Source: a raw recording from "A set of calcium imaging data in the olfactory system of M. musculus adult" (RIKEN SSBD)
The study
Two-photon GCaMP imaging in living adult mice of olfactory sensory neurons and of mitral/tufted cell dendrites in olfactory bulb glomeruli, under controlled nasal airflow. Series vary airflow rate, odor, dilution, and periodic versus continuous airflow.

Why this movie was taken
It is one trial of many, not chosen for what it shows, and may be uneventful. It films the olfactory bulb, mitral/tufted cells (dendrites in glomeruli, inferred); GCaMP variant and genotype are not recorded. Odor: guaiacol 1:1000 (inferred from the file label). Airflow is periodic, one artificial sniff per 0.6 s (inferred). Odor onset, about 54 s, is inferred from sampled trials of the series, not recorded; no offset is given. Both panels show the same 509 x 24 µm strip, 0.66 µm per pixel (enlarged 3x). Top: fluorescence, gray, lightly smoothed. Bottom: dF/F against the 47-52 s mean, 4 µm blur: black no change, red +30%, yellow +80%, white +150% or more (clipped), blue -25%, cyan -50%. 207 frames, 0.106 s apart, each the mean of 3 scans, cover 47.0-68.8 s of a 76 s recording. Detector offset is not subtracted; motion and bleaching are uncorrected.

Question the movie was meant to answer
Does mitral/tufted cell calcium change during guaiacol presentation with periodic airflow, and if so where, when and with what relation to the sniffs?

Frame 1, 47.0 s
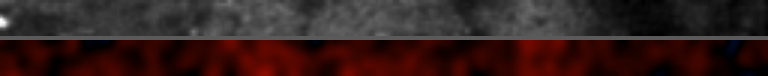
Mitral and tufted cells are the output neurons of the olfactory bulb, and each sends its apical dendrite into one glomerulus, where a tuft receives glutamate from sensory axons that share a single odorant receptor. Depolarization opens calcium channels and NMDA receptors in the tuft, and GCaMP reports the calcium that enters; periglomerular and short-axon cells restrain this drive. In other work, sensory neurons also respond to airflow itself, so sniffing can pace the bulb without odor. Here an artificial sniff every 0.6 s will later carry guaiacol, testing which glomeruli respond and whether they follow each sniff.

The strip probably crosses several glomeruli: GCaMP-bearing neuropil forms patches roughly 60-110 µm wide, about the size of mouse glomeruli, separated by dimmer gaps that may be juxtaglomerular cells, vessels or weakly labelled tissue. About 7 s before the inferred odor onset, calcium is already modestly above the pre-odor mean, mostly by less than 30% and most clearly in the brighter patches. That fits the tufts being caught near a peak of airflow-driven or spontaneous activity, shared across glomeruli. One frame cannot show sniff locking, and bleaching or a small focus shift could also raise this early signal.

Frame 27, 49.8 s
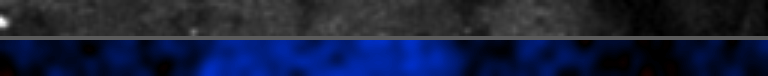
Before guaiacol, the tufts are already cycling, and this is probably airflow-driven calcium. Across most of the strip it rises and falls about once every 0.6 s, peaking near 47.1, 47.7, 48.3, 48.9 and 49.5 s and swinging roughly 10-15% either side of the pre-odor mean. The low at 49.8 s is one of these troughs. The repeated return to high calcium rules out bleaching as the main cause, and the match to the inferred sniff makes airflow the likely pacemaker.

The glomeruli are not in step, which corrects my idea of a simple shared peak. The bright patch beside the dark gap peaks near 47.5, 48.1, 48.7 and 49.3 s, about 0.15 s ahead of its neighbours, or a quarter of the cycle.

Different receptor input, local inhibition or tufted-mitral mix could shift its phase; in other work tufted and mitral cells lock to different parts of the sniff even without odor (PMC7378796). The opposite signs argue against a uniform focus shift, and the tissue moves sideways by less than 1 µm, though small local movement in depth remains possible.

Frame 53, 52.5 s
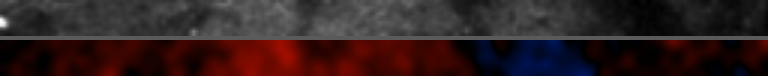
Before guaiacol, the tufts keep repeating the same calcium cycle, which strengthens the case for sniff locking. The large group of glomeruli peaks near 50.1, 50.7, 51.3, 51.9 and 52.5 s, one peak per inferred sniff. The matching lows at 49.8 and 51.6 s are three of these cycles apart, so no slower 1.8 s rhythm is needed. Without an airflow trace, an internal rhythm at the same period is not excluded.

The glomerulus beside the dark gap keeps its own phase, peaking near 49.9, 50.5, 51.1, 51.7 and 52.3 s, each time roughly 0.15-0.2 s ahead of the others. It is therefore already below baseline at 50.2 and 52.5 s while its neighbours are high. It may receive earlier sensory input, differ in its mix of tufted and mitral dendrites, or be cut short by local inhibition.

The cycles are not identical: the glomeruli farthest from the gap rise more at 50.7 than at 52.5 s, perhaps reflecting variable airflow drive or local inhibition. This gives the baseline rhythm against which an odor response must be judged.

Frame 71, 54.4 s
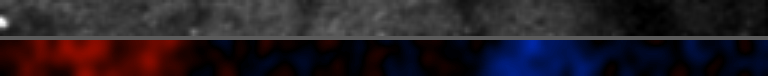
The tufts are still following airflow at a steady one cycle per inferred sniff. The large group of glomeruli peaks near 53.1, 53.7 and 54.3 s and falls below baseline between peaks, at 52.8, 53.3 and 54.0 s.

The glomerulus beside the dark gap rises while the others are still low, peaking near 52.9, 53.5 and 54.1 s. It leads by about 0.15 s, a quarter cycle rather than a half, and so has already fallen when its neighbours peak. Different receptor input or inhibition that ends its peak early could separate them.

Near inferred guaiacol onset, the large group splits. All of it reaches its usual 10-15% peak at 54.3 s, but at 54.4 s the middle tufts have dropped to baseline while the farthest tufts hold near 11%. This might be early odor drive, but the level remains within the pre-odor range, and a slightly longer airflow peak would look the same.

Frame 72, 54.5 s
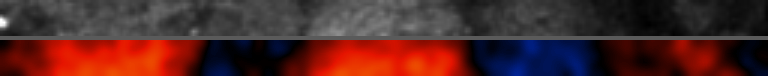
Guaiacol has probably now begun to drive selected glomeruli. Within 0.1 s, tufts of the brightest middle glomerulus go from baseline to about a third above it, and the farthest tufts, which had held near 11% at 54.4 s, reach a similar level. Both exceed the 10-15% pre-odor swings, so the farthest tufts' failure to fall now looks more like the start of this response. Such a fast, steep rise suggests synchronized sensory input depolarizing many tufts together. It comes near the expected trough of the airflow rhythm, about 0.4 s before the next airflow peak was due, so it is not simply a larger version of the usual cycle.

The response is patchy. Tufts between the two active glomeruli stay at baseline. Different receptor tuning could explain this. The glomerulus beside the dark gap is about 8% low, just as in the same part of earlier cycles, so it need not be inhibited yet. Dim tissue beyond it rises modestly. Sharp borders between opposite changes make uniform motion unlikely. An unusual sniff remains possible until the response repeats.

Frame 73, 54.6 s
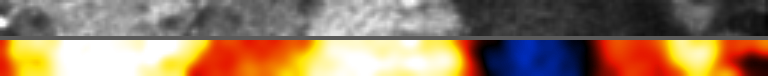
Guaiacol is now strongly driving selected glomeruli. Within 0.1 s, calcium in the farthest tufts and the brightest middle glomerulus climbs from about a third to roughly 140-150% above baseline or more, where the scale clips. That is about ten times the pre-odor swings, so an unusually strong plain sniff is now unlikely. So steep a rise probably reflects synchronized glutamate release from sensory axons, with NMDA and voltage-gated channels admitting calcium as many tufts depolarize together.

Recruitment is graded. The tufts between these two glomeruli, near baseline a moment ago, reach only about 40-45%, from weaker or later receptor drive, spread of excitation, or scattered light from bright neighbours. Beyond the dark gap, a patch about 35 µm wide passes 100%, so the modest rise there was probably an early response.

The early-phase glomerulus beside the gap stays below baseline despite its active neighbours. Its usual peak is due at about 54.7 s; missing it would favour inhibition over phase alone.

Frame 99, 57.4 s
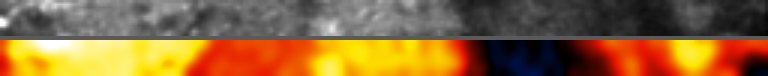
Guaiacol now drives a repeating, sniff-paced response rather than a single burst. The farthest tufts and brightest middle glomerulus return to about 150% or more every 0.6 s and drop to roughly 40-85% between peaks. Fluorescence at their peaks falls little over these five sniffs, so they adapt weakly. Activity stays raised even at the low points, probably from continuing drive plus slow calcium clearance and GCaMP decay. Their peaks now come about 0.1 s earlier in the sniff than the plain airflow peaks did, as stronger input would produce.

The tufts between them do adapt. They reach about 110% at 54.8 s, then about 80, 70 and 60% on later sniffs, and their low points fall from 40% to near 10%. Neighbours that hold steady cannot cause this by scattered light, so these tufts have their own, fading input or growing inhibition. They also peak slightly later than the middle glomerulus.

The early-phase glomerulus misses its 54.7 s peak and sinks to about -17% at 54.8 s. Brief peaks return from 55.8 s at or just above baseline, each followed by a fall below it as neighbours peak. Phase alone does not explain the missed peak; inhibition from periglomerular or short-axon cells, then partial release, probably does. Reduced glutamate release is an alternative, since suppressed tufts in other work usually show it (PMC8059884).

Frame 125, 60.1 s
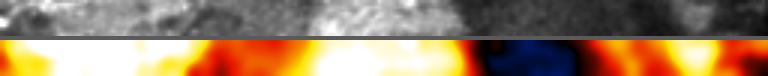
The sniff-paced guaiacol response holds in the two strongly driven glomeruli, with little sign of adaptation. They reach about 150% or more near 57.8, 58.3, 59.0, 59.5 and 60.1 s, with low points near 55-60% in the farthest tufts and 40-50% in the middle ones. Each cycle has a steep rise and gradual decay, as expected if a brief glutamate volley each sniff loads calcium faster than it clears. The patch beyond the gap follows suit.

The tufts between them keep weakening, from about 58% at 57.8 s to about 44% by 59.6 s, less than half of their first response, and they nearly reach baseline between sniffs. Receptor adaptation, synaptic depression or growing inhibition could cause this.

The early-phase glomerulus still cycles, peaking about 5-10% above baseline when its neighbours are lowest and falling as they peak. It is negative at 58.3 and 60.1 s, phases where it was positive before odor, so inhibition probably cuts each peak short, moving it about 0.15 s earlier.

Two small spots are accumulating calcium: since 55.7 s their low points have climbed from about 70 and 50% to about 90 and 70%, while those of the tufts have not. They are probably juxtaglomerular somata that clear calcium slowly.

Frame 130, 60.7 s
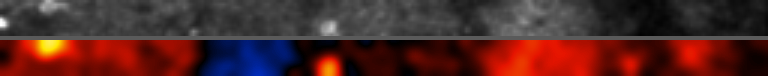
The tufts are losing their guaiacol drive: the deepest fall since odor onset takes the farthest glomerulus from about 150% to 20% and the brightest middle one almost to baseline, well below their earlier low points of 40-60%. Through this fall calcium roughly halves every 0.1-0.2 s, so clearance and GCaMP decay are fast; the raised lows I partly blamed on slow clearance more likely needed continuing input. The next upstroke is just due and has not appeared, so odor has probably ended, though a weak or delayed sniff is possible until the next cycle.

The tufts between them undershoot to about -10%, perhaps from lingering inhibition or the usual airflow trough. The early-phase glomerulus climbs from about -7% to nearly +30%, at its expected peak but well above its pre-odor peaks of about 11%. That suggests airflow continues and its inhibition has lifted, though rebound could add to it.

Two spots roughly 10-20 µm wide stay well above baseline, probably the juxtaglomerular somata that clear calcium more slowly.

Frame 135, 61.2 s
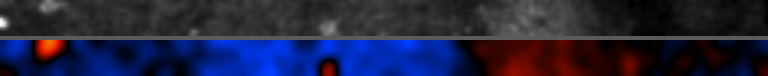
The tufts have lost their guaiacol drive and are settling below their pre-odor calcium level. The farthest glomerulus falls from about 20% above baseline to slightly below it. The brightest middle glomerulus and the tufts between them sink to about -17 to -20%, mostly by 61.0-61.1 s. No new upstroke appears in the strongly driven glomeruli although one was due near 60.7 s, so a delayed sniff is now much less likely and odor has probably ended. Even the ordinary airflow rise is missing there. Post-odor inhibition, intrinsic afterhyperpolarization or tired receptors could produce this silence and the undershoot, which goes slightly beyond the usual airflow trough.

The early-phase glomerulus falls too, from nearly 30% to about 3% by 61.1 s, so its rise was brief, as an airflow peak or rebound would be. Its upturn to about 10% at 61.2 s is small but comes when its next peak is due.

The two small spots fade over the whole 0.5 s, one to about half and the other to about a quarter of its level at 60.7 s. This supports somata with slower clearance, especially in the farthest glomerulus, and argues against uniform dimming.

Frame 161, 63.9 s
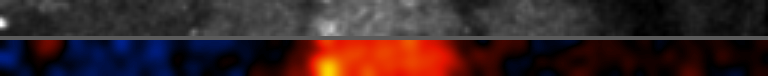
Airflow apparently continues, yet the strongest guaiacol responders first stay silent. The early-phase glomerulus peaks at 25-28% at 61.3 and 61.9 s, more than twice its pre-odor peaks, while the farthest tufts drift near -10% and the brightest middle ones stay at about -15 to -20% through 61.8 s, both without a clear sniff rhythm. The tufts between cycle only weakly. Post-odor inhibition, afterhyperpolarization or adapted receptors could silence the responders, and strong peaks beside them fit release from inhibition or rebound.

The middle glomerulus then becomes active almost alone, building sniff by sniff: about 10% at 62.0 s, 40% at 62.7 s, 53% at 63.2 s and 57% at 63.8 s, with falls to baseline or below between. The 0.6 s spacing supports renewed airflow-paced input. The farthest glomerulus regains a faint cycle but stays below baseline.

Residual guaiacol could explain this if the middle glomerulus's receptor is more sensitive; incomplete clearance is suspected in other artificial-sniff work (PMC6597857). Clearing odor alone should weaken, however, so the growth also needs recovery from suppression, or an off-response. Meanwhile the early-phase glomerulus falls back to peaks of 11-17%. The small spot at the middle glomerulus's edge follows each burst.

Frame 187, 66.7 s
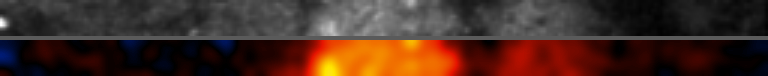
The brightest middle glomerulus is still responding after odor has probably gone, and its drive is phasic. Its tufts peak at about 55-65% on every sniff, near 64.4, 65.0, 65.6, 66.2 and then again by 66.7 s, and fall to within about 5% of baseline between peaks. The growth of the first bursts has levelled off, and sniff pacing is now directly seen. Four seconds of repetition favours lingering guaiacol at a sensitive receptor over a brief rebound. A longer off-response would look the same, although in other mouse work odor-on and odor-off ensembles barely overlap (PMC13066794), whereas this glomerulus does both.

The other tufts are recovering. Peaks in the tufts toward the farthest glomerulus climb from near baseline to about 10%, and the farthest ones from just below baseline to about 5%, so their undershoot is fading. At 64.9 s the middle glomerulus is already near 50% while they are still about 5% low, perhaps because stronger input fires it earlier in the sniff.

The early-phase glomerulus cycles regularly, reaching about 10-17%, near or slightly above its pre-odor peaks, so its guaiacol suppression probably needed stronger or broader activity.

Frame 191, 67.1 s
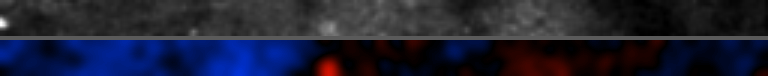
The tufts have just passed through the peak and decline of one airflow cycle, and the brightest middle glomerulus still carries extra drive. Its tufts peak at about 63% at 66.8 s, then fall steadily through 48 and 21% to baseline by 67.1 s. A fall with no plateau suggests that input was brief and that clearance began at once, perhaps helped by inhibition. The farthest tufts and those between peak in the same frame at only 9-12%, then sink to about -10 to -15%. The glomeruli therefore seem to share a sniff but differ in strength.

The early-phase glomerulus is already falling from about 17% at 66.7 s, dips just below baseline at 66.9-67.0 s, and recovers slightly as its neighbours sink. That fits its usual lead of roughly 0.1-0.2 s.

The small spot at the middle glomerulus's edge remains near 25% when the surrounding tufts reach baseline, so slower clearance may contribute after all, perhaps in a soma.

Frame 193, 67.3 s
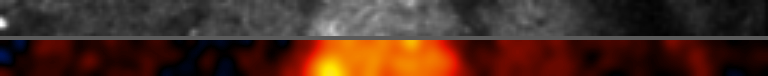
The next sniff has driven the brightest middle glomerulus again, repeating the 0.6 s cycle. Its tufts accelerate from baseline to about 20% and then 53% above it within 0.2 s, roughly half a second after the 66.8 s peak. Such broad, simultaneous loading fits a fresh sensory volley and further supports sniff pacing, but cannot separate lingering guaiacol from a lasting off-response.

The middle glomerulus seems to fire slightly before its weaker neighbours. At 67.2 s it is already clearly rising while the adjacent tufts remain near -11%; these and the farthest tufts reach only about 5% at 67.3 s. Folding the recent cycles gives a lead of only a few hundredths of a second, whereas before odor they were in step. Stronger input probably reaches threshold sooner, although early inhibition could also delay the others.

The early-phase glomerulus reaches about 13% by 67.2 s and has levelled off while the middle one still climbs, supporting its lead. The edge spot rises from about 25% to about 80%, so it shares this drive on top of any slower clearance.

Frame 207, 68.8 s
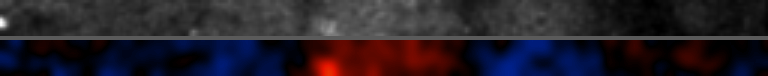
The brightest middle glomerulus keeps firing on each sniff, with little decline about 8 s after odor probably ended. Its tufts peak near 60% at 67.4 and 68.0 s and about 55% at 68.6 s, dropping to near baseline at 67.7 s, 6% at 68.3 s and 12% at 68.8 s. Input this durable probably reflects guaiacol lingering at a sensitive receptor, though a long-lasting change in the airflow response could look the same.

The firing order also holds. At 67.8 s the early-phase glomerulus is about 10% up and the middle one is rising, while tufts toward the farthest glomerulus are still low. At 67.5 s those distant tufts are just past their 11-12% peak while the early-phase glomerulus has already fallen.

The distant tufts dip to about -10% at 68.3 s, within the pre-odor range, and their peaks are also back to normal. Guaiacol thus added strong, selective drive to an ongoing airflow rhythm. Only the middle glomerulus clearly kept it, although the patch beyond the dark gap also peaks slightly higher than before odor, at about 10% rather than 4%.

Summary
Mitral and tufted cell tufts receive sensory input in glomeruli, and GCaMP reports the calcium that enters when they depolarize. Before odor (47.0-54.4 s), most tufts cycled about 10-15% either side of baseline, once per inferred 0.6 s sniff; one early-phase glomerulus led the rest by about 0.15 s.

Guaiacol drive appeared at 54.5 s in the farthest and brightest middle glomeruli, reached about 150% or more at 54.6-54.8 s, and repeated on each sniff through about 60.1 s with little adaptation. A patch beyond the dark gap joined in. The tufts between reached about 110% at first but adapted to about 44%. The early-phase glomerulus lost a peak, then kept only brief, low ones. Synchronized glutamate release probably drove the rises, while local inhibition probably held the early-phase glomerulus down.

Activity collapsed from 60.1 to 61.2 s, so odor had probably ended. The strong responders then showed no clear sniff rhythm until about 61.9 s, while the early-phase glomerulus gave its largest peaks, 25-30%. The middle glomerulus alone resumed strong bursts, growing from 10% at 62.0 s to 55-65% on each sniff from 63.8 s. By 68.8 s it was near a trough at 12%, while the other tufts had regained their ordinary rhythm.

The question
The movie answers largely, for one trial. Calcium clearly changes during presumed guaiacol: 54.5 and 54.6 s show fast, selective recruitment of two glomeruli, and 60.1 s shows it sustained, with the early-phase glomerulus below baseline at its usual peak phase. The fall by 61.2 s marks the probable end.

The 0.6 s rhythm is directly resolved before, during and after odor. During odor the driven glomeruli peak about 0.1 s earlier in the cycle than under plain airflow. No airflow or odor trace is available, however, so absolute sniff phase, odor latency and true offset remain unknown. One trial without an odor-free control cannot establish reliability. Sideways motion is under 1 µm, but possible depth movement limits confidence in small negative changes, and the unsubtracted detector offset makes all percentages too small.

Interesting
1. The middle glomerulus falls silent for about a second after odor, then bursts with growing strength and keeps going (62.0-68.8 s). Guaiacol may linger at a sensitive receptor, but clearing odor alone should not grow, so recovery from suppression or a lasting off-response may contribute. Persistence is clear in this trial; the cause is uncertain. Compare dilutions, record odor concentration, and stop airflow after odor.

2. The early-phase glomerulus is suppressed during guaiacol yet peaks at 25-30% at 60.7, 61.3 and 61.9 s, while its neighbours are silent, then returns to 10-17%. Broad activity may recruit inhibition through periglomerular or short-axon cells; in other work, suppressed tufts usually also receive less glutamate (PMC8059884). I am fairly sure of suppression and overshoot, less of their source. Block GABA receptors locally, or silence short-axon cells, while imaging sensory axons too.

3. Glomeruli respond alike to sniffing but adapt differently: the tufts between two steady responders lose more than half of their response in ten sniffs. Receptor adaptation, synaptic depression or growing inhibition could do this. I am sure of the decline, not its cause. Image glutamate or sensory axons at the same glomeruli, and vary sniff rate.

